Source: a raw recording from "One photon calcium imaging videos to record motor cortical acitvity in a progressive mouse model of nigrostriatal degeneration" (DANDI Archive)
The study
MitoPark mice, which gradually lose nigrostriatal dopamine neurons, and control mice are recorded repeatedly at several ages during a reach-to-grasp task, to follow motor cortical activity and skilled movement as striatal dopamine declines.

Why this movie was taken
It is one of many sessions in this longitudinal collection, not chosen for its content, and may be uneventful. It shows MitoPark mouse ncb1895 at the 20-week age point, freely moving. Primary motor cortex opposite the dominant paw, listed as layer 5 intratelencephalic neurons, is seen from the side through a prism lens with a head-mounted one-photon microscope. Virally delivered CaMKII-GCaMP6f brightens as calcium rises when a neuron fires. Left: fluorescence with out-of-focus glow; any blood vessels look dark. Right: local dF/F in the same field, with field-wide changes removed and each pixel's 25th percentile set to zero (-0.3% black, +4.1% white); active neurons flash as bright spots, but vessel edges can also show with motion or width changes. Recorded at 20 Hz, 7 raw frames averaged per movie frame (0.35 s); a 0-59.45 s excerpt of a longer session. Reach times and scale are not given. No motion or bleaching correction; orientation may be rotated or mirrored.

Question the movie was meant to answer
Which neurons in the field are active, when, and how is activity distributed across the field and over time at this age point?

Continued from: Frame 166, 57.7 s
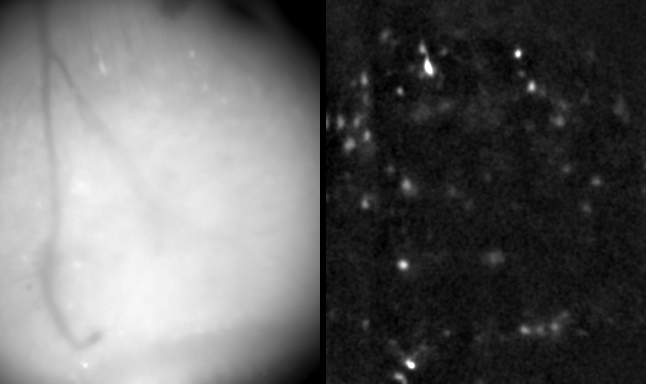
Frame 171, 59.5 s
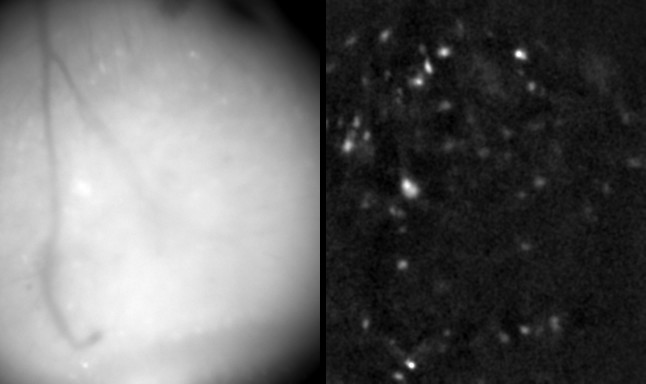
Firing moves to other members of the upper-band cluster and to a neuron between the vessel branches, so the excerpt ends with activity still being handed on. The tapered neuron continues the decline that began about 56.7 s: its soma reaches half its peak by about 58.6 s and roughly a third by 59.5 s, as expected if its burst has ended and calcium is being cleared. Neighbours on either side emerge from 58.4 s and are bright by 59.1 s. A cell deeper in that band peaks earlier, near 58.4-58.8 s, then dims, fitting staggered recruitment by shared input.

Between the branches, the moderately active neuron dips at 58.4 s, then flares by 59.1 s with a strong raw spot, suggesting a new burst. Its two-lobed shape may include an overlapping cell, and the faint strand above it may be a dendrite. The vessel darkens at 59.1 s, so motion could accentuate that strand, but the soma was rising by 58.8 s and stays bright as the vessel outline fades.

Across the vessel, the group persists and one cell strengthens. The deep-border row weakens.

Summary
Excitatory neurons in this motor cortex fire in sparse bursts. Spikes open calcium channels, GCaMP6f brightens, and the signal typically fades over 1-2 s as firing stops and calcium is cleared. Activity passes between scattered cells while most tissue stays near baseline, and the number of active cells waxes and wanes. About 18 are active at 0.0 s, only a handful at 4.2 s, about 30 at 9-12 s and about 10 at 14.7 s. Firing rebounds to nearly 30 cells around 20 s, surges again at 23-24 s, then sinks to about six at 30.1 s. A broad bout follows, holding at roughly 25-30 cells from 35 to 42 s. By 45 s fewer, stronger cells dominate, and a mid-band group hands firing on until about 50 s. After another lull at 52-54 s, an upper-band cluster, a group across the main vessel and a neuron between its branches take turns to 59.5 s. Staggered onsets probably reflect shared excitation reaching cells with different inputs or thresholds. Some somata light up with thin parallel processes, probably apical dendrites. Dopamine's contribution cannot be judged from this mouse alone.

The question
The movie answers this partly. Active neurons are concentrated in the upper and middle bands and across the main vessel, with another row along the deep border; much of the tissue between is quieter. Turnover and the lulls are clear: sideways tissue movement is under a tenth of a soma width and does not create them. Exact cell counts and spike times are not clear, because glow, overlap, possible focus shifts and 0.35 s averaging limit them, and removing field-wide changes could hide global synchrony. Without reach times, movement coding cannot be tested. One-minute recordings from two control mice of the same age also show activity waxing and waning more than independent cells would, and bursts lasting over 5 s, so neither feature by itself marks dopamine loss. A few short clips cannot test for a difference in degree.

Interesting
1. One compact, round upper-band neuron fires repeatedly for seconds at a time, at about 9-15, 32-35, 39-50 and 57-59 s, always at the same place. I am fairly confident it is one cell. At 0.0 s a larger, elongated neighbour overlaps this site, and at 59.5 s a second cell appears against it. Cell extraction, then comparing ages and controls, would show whether such persistence changes with dopamine loss.

2. Several somata brighten with straight, parallel processes (for example at 42.7 and 44.8 s). In the brightest, at 56-58 s, soma and probable dendrite peak together and the dendrite fades faster. Spikes invading the dendrite, followed by quick clearance from a thin process, would explain this; a separate dendritic event is not needed. Two-photon imaging of soma and dendrite together would test it.

3. Population firing swings between lulls and surges over several seconds, with locally staggered recruitment. The swings exceed what shuffling the cells' timing predicts, so they are shared, but their cause is unknown: behaviour, arousal or recurrent cortical drive could all contribute. Aligning the full session with reach video and pupil size, then silencing thalamic input, would help distinguish these.

